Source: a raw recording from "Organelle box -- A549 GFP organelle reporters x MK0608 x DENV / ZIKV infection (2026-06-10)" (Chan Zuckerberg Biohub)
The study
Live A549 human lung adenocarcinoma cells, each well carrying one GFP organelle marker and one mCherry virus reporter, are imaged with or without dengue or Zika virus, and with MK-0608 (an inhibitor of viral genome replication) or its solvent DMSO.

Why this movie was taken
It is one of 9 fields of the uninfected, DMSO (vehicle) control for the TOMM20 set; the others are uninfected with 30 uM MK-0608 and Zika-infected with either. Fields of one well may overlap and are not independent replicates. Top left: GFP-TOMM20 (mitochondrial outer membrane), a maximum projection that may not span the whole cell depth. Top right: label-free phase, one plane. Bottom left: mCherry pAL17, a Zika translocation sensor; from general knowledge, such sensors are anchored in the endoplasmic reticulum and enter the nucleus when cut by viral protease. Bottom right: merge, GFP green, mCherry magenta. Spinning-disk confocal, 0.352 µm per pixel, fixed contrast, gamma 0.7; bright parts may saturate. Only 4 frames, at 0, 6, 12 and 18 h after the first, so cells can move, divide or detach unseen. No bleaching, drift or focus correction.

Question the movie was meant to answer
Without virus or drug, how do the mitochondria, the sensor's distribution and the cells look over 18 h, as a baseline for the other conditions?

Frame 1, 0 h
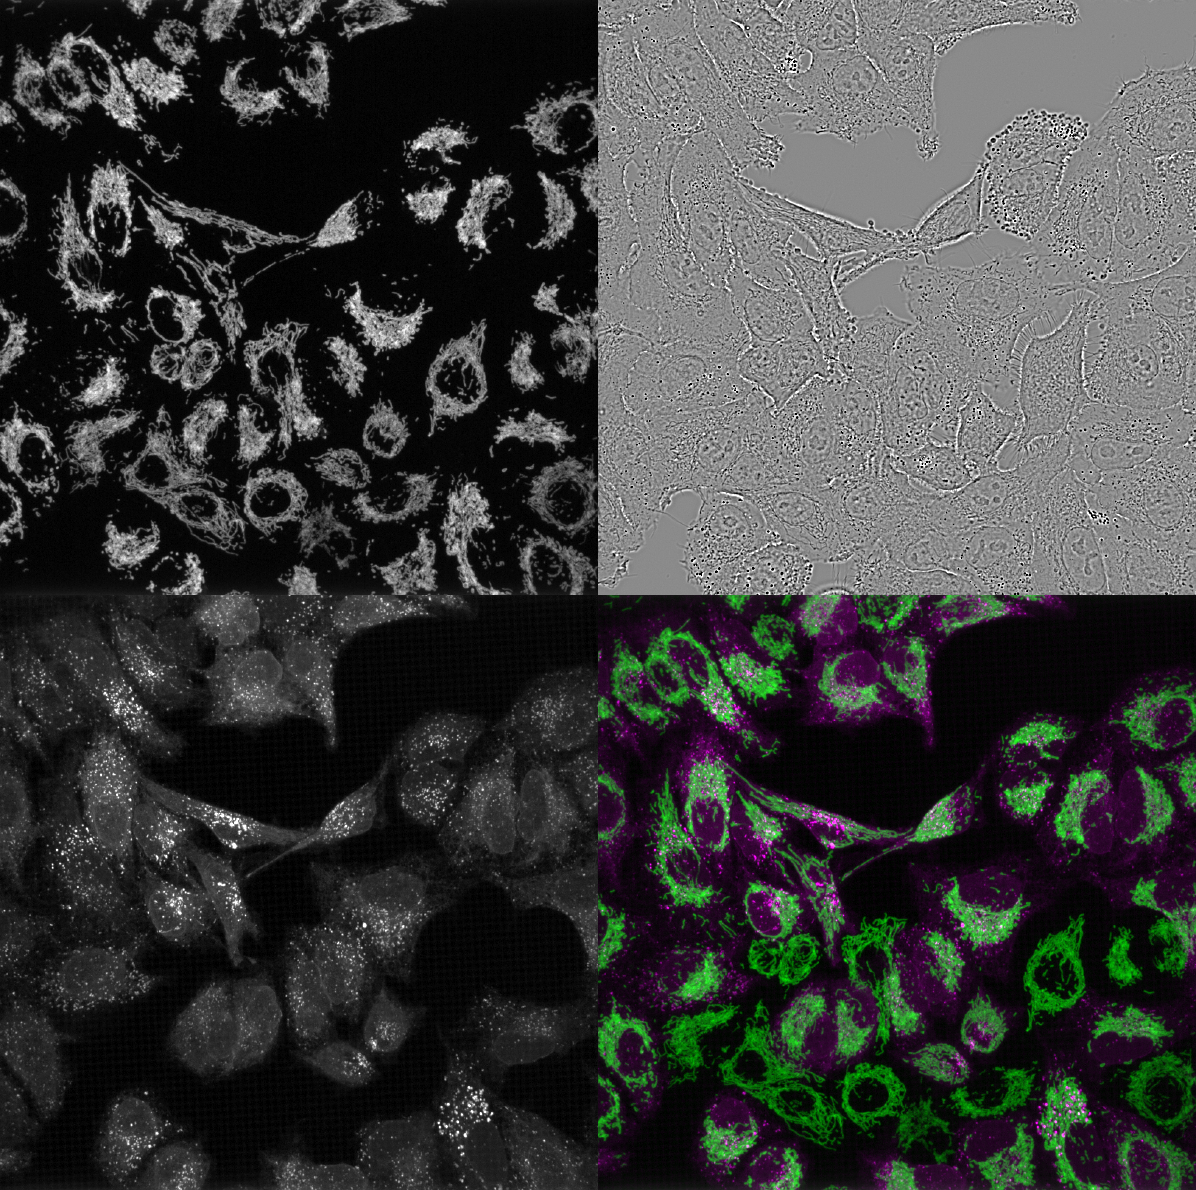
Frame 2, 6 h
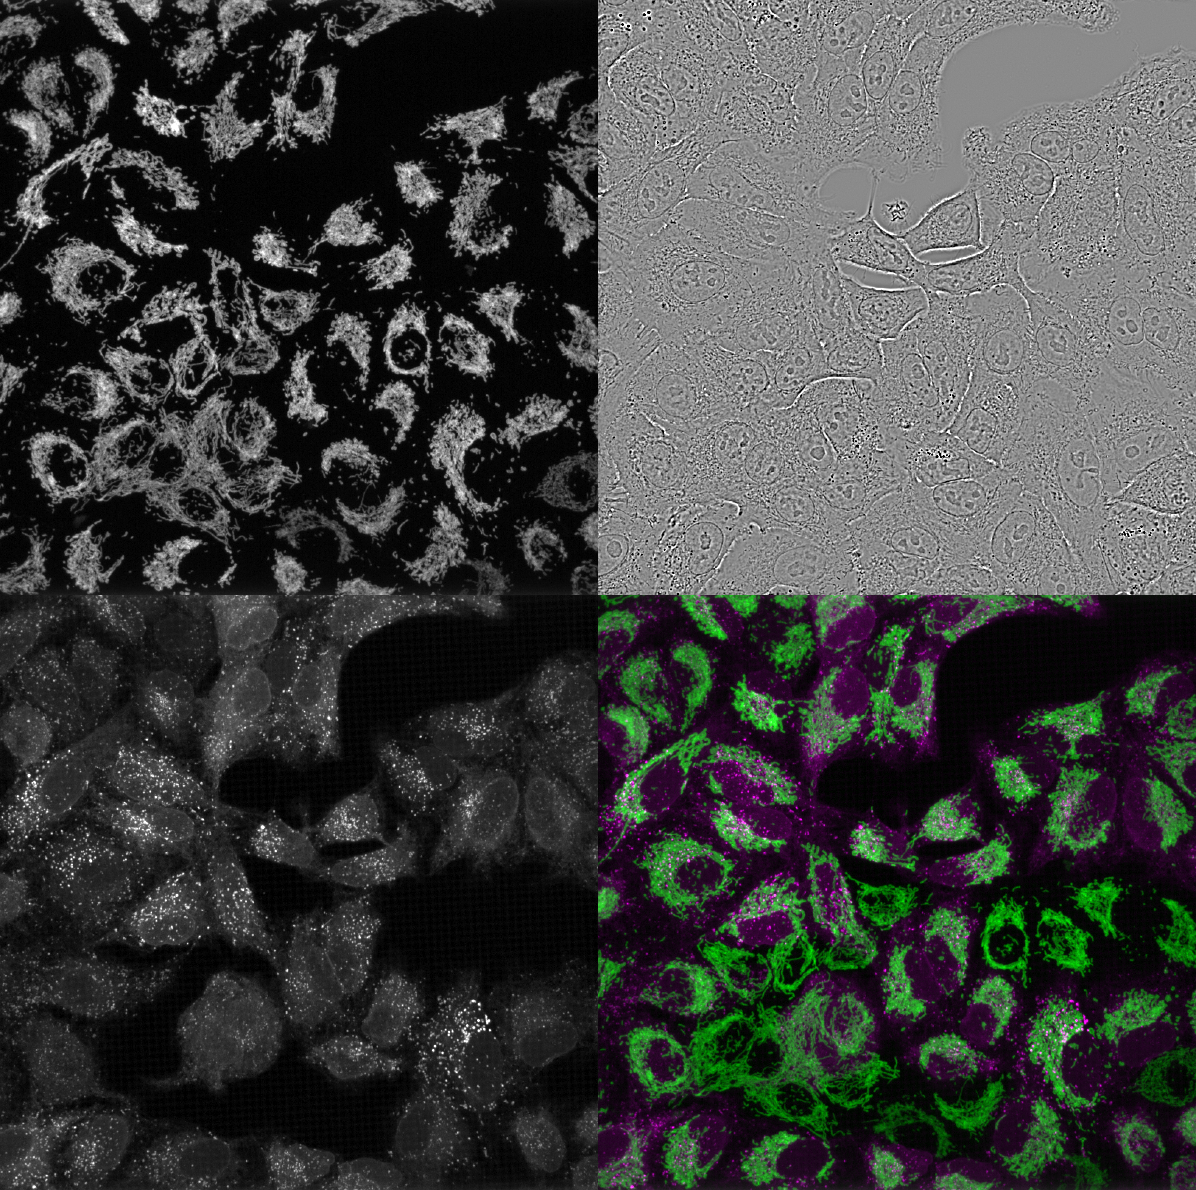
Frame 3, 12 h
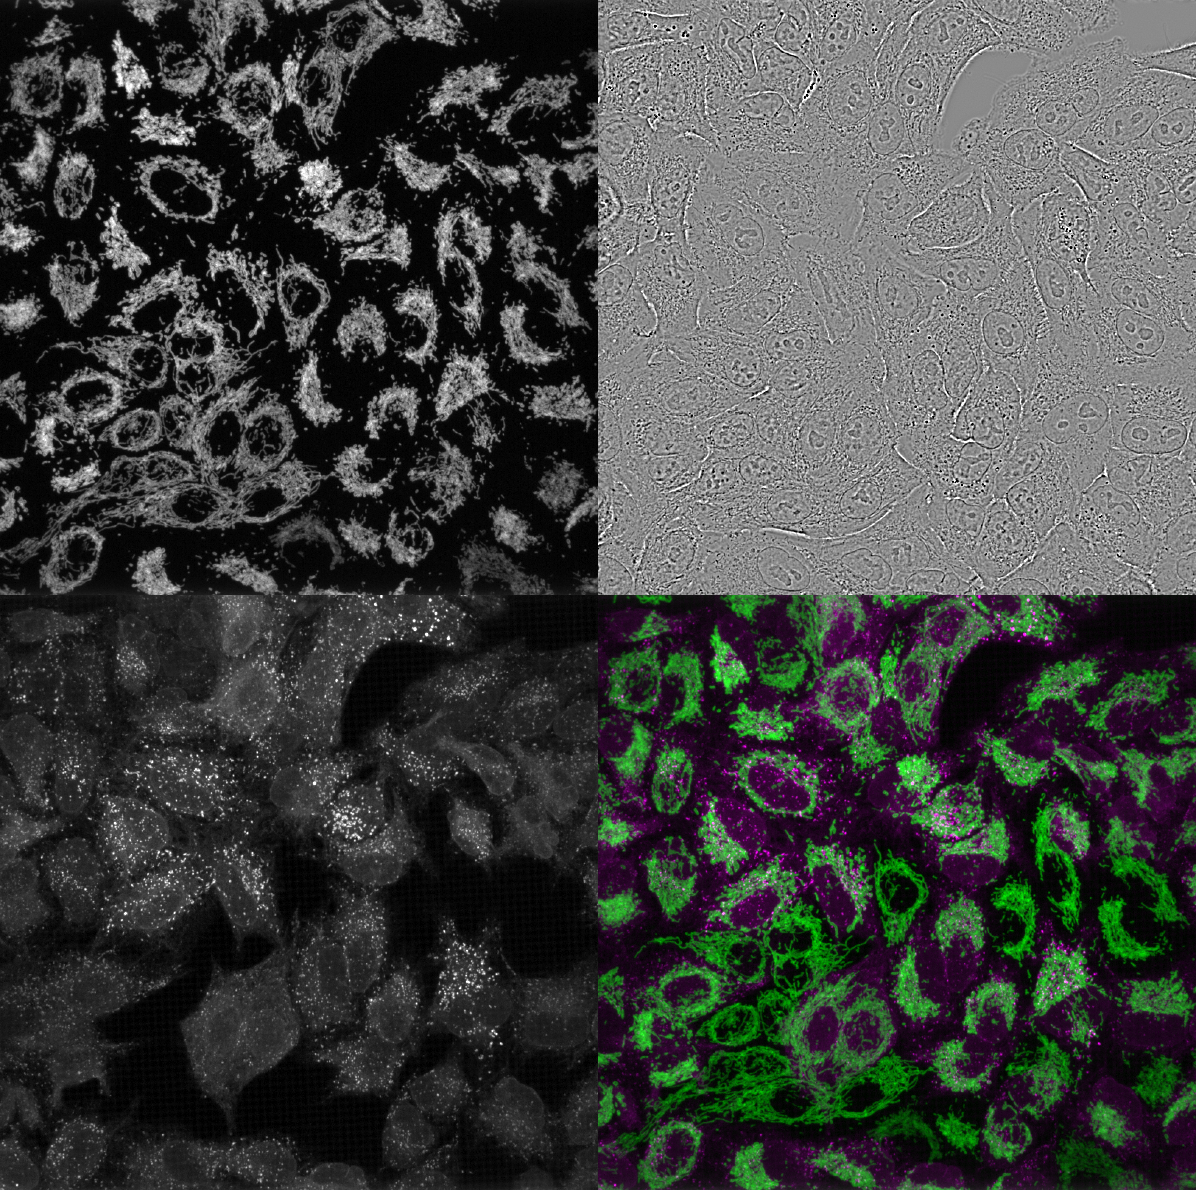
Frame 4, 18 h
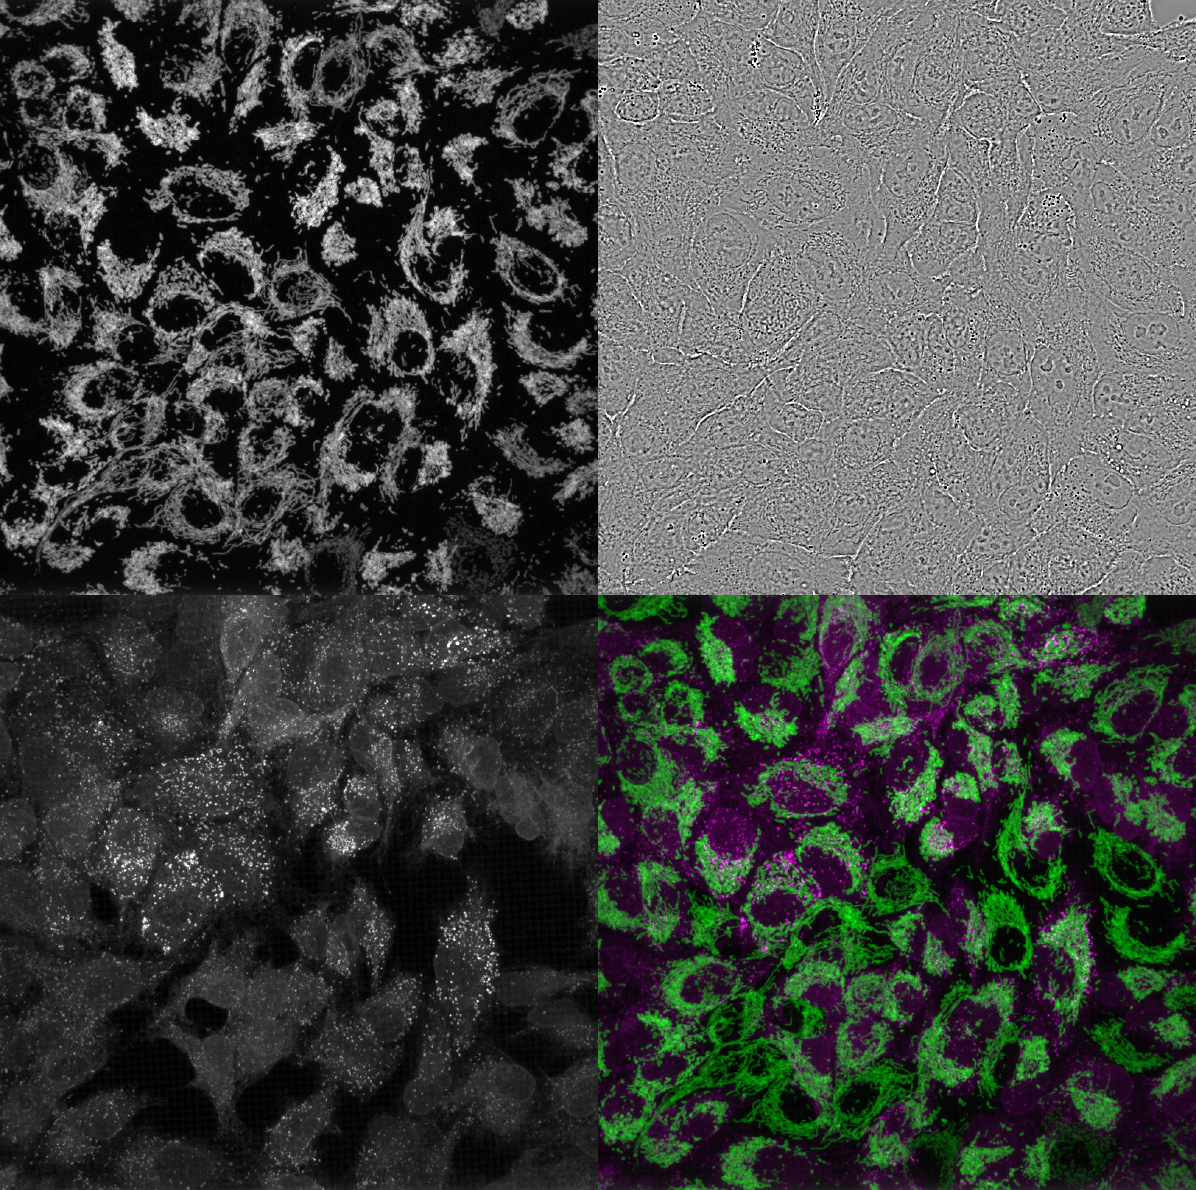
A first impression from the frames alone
Mitochondrial form seems to go with sensor level: sensor-poor cells carry long threads and open perinuclear baskets, sensor-positive cells more often carry compact granular clumps. Frames: the cells that lack mCherry in the merge are largely those with long, resolvable TOMM20 threads or complete nuclear baskets. This already holds at 0 h, before crowding, and includes an elongated thread-rich cell well away from the main cluster. Many sensor-positive cells hold dense, short, one-sided clumps. Inference: an overexpressed ER-anchored sensor could alter ER-mitochondria contacts, ER stress or fission, or sensor loss could mark a flatter subclone. If real, the reporter would bias the mitochondrial baseline in every condition. Exceptions exist and cell thickness in the projection could produce the same impression.

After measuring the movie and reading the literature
Sensor-negative cells have slightly more thread-like mitochondria
In the images checked, cells without the red virus sensor had mitochondria that looked slightly more thread-like than those of cells carrying it, but the two groups overlap widely, the difference does not grow with sensor level, and whether the sensor, inherited cell differences or cell thickness causes it is untested.

Three tests the claim needs could not be made: cell thickness, cells without any sensor line, and an inert ER-anchored mCherry. Local density was not controlled either. What follows is an association in 2 wells.

The reader saw that A549 cells lacking the mCherry Zika sensor seem to carry long mitochondrial threads and complete nuclear baskets, while sensor-positive cells carry granular clumps.

The two classes are real: 173 of 1267 mitochondrial objects are near background and only 5 are intermediate.

The thread half holds modestly. In the GFP panel alone, negative cells are more line-like in 16 of 17 movie-frames with enough of them; one control field, testable at one frame, goes the other way. Comparing each negative with positives of similar mitochondrial area and GFP level leaves the difference at all four times, with 62-83% of negatives higher. Label-hidden scoring found long threads in 12/29 negative vs 4/29 positive cells at 0 h and 8/25 vs 3/25 at 18 h.

Much counts against a strong version. Sensor status explains 4-6% of the variation. Counting each spatial group once, and leaving out the main movie, only one of four frames stays below 0.05; coherence is then significant at no frame even with the main movie. Branch length does not differ and reverses in the main movie at 0 h. The main movie's own 0 h eye score is not significant (p=0.31). Many positive cells carry threads, notably in the MK-0608 field.

The basket half fails: 13/29 vs 11/29 at 0 h and 9/25 vs 8/25 at 18 h. It was suggested by this field, with 4/12 vs 1/12.

The cause is untested. Line-likeness does not fall with sensor level among 735 positive objects (rho 0.03), although apparent width rises weakly (rho 0.12). A step without a slope fits inherited cell state, and negative cells sit together and have dimmer GFP-TOMM20. A549 does contain subpopulations. A saturating sensor effect would look the same, and an overexpressed ER contact-site protein can fragment mitochondria (PMC5358331). The projection could also contribute: in thick cells overlapping threads look granular, and height is unknown.

The record does not mention this and no paper was found. What is left is a small caveat: treat sensor-negative cells separately when scoring mitochondria.

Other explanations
1) Flatter or better-resolved cells in the projection (about 22%). FOR: ridge rises with mitochondrial area among positives (rho 0.23); height was not measurable. AGAINST: negatives do not have larger mitochondrial area (medians smaller), and matching on it leaves the difference. Not excluded.
2) The sensor, or its transduction and selection, makes mitochondria less thread-like (about 20%). FOR: difference remains after matching GFP and area, in 2 wells; width rises weakly with sensor (rho 0.12). AGAINST: ridge has a step at zero, already against the lowest-sensor quartile (AUC 0.68-0.78), and no slope; coherence slopes the other way. A saturating effect is not excluded.
3) GFP-TOMM20 dose, brightness or display (about 8% as sole cause). FOR: width rises with GFP (rho 0.35) and negatives are dimmer. AGAINST: ridge does not follow GFP among positives (rho -0.01) and differs against the dimmer half of positives (AUC 0.67-0.79).
4) Chance, repeated cells and multiple testing, or the magenta overlay (about 7%). FOR: coherence and branch length fail at clump level; the p values are uncorrected. AGAINST: 16 of 17 movie-frames agree for ridge, and all mitochondrial measures use the GFP panel, not the merge. The overlay may explain part of the basket impression.

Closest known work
Nearest: PMC5358331 (opened in passages): in HeLa, overexpressed non-myristoylated Stbd1, an ER transmembrane protein, tightens ER-mitochondria contact with fragmented, clustered mitochondria; silencing gives more connected networks. Same kind of effect as the reader proposes; differs as a specific contact-site protein with a large effect. What is left as new: only a small association of sensor status with mitochondrial form in this A549 line.
PMC9640912 (opened in passages): FlavER, an ER-anchored flavivirus-protease reporter; stable expression did not change dengue titre; the passages read report no check of mitochondria against reporter level.
PMC6883680 (opened in passages): parental A549 contains epithelial and mesenchymal-like subpopulations, and mitochondrial mass differs between subpopulations. Makes the subclone reading plausible; the passages read do not compare network form.
PMC11763985 (opened in passages): effects of epithelial-mesenchymal state on mitochondrial form are context-dependent.
PMC11493642 (abstract only): A549 holoclones and paraclones differ in behaviour.
PMC7392891 (abstract only): transgene silencing or loss makes lines unstable.

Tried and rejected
A first segmentation merged negative and positive neighbours; replaced by one split by sensor class. Angular coverage followed the eye basket score (rho 0.50) and gave no consistent difference. Branch length is an unreliable thread measure at 0 h (rho 0.10). Ridge, the measure that shows the effect best, was one of several tried; it follows the eye thread score (rho 0.50 and 0.59). Negative cut-offs of 0.009 and 0.02 agree. Saturated pixels are at most 0.09% per panel in the main movie. Projection could contribute: overlapping mitochondria in thick cells look granular. Reduced size and gamma affect sub-pixel width most. Six-hour sampling matters little, since comparisons are within a frame, but the same cells recur between frames. No multiple-comparison correction. A local-density control and field-level averaging over time were not run within the call limit.

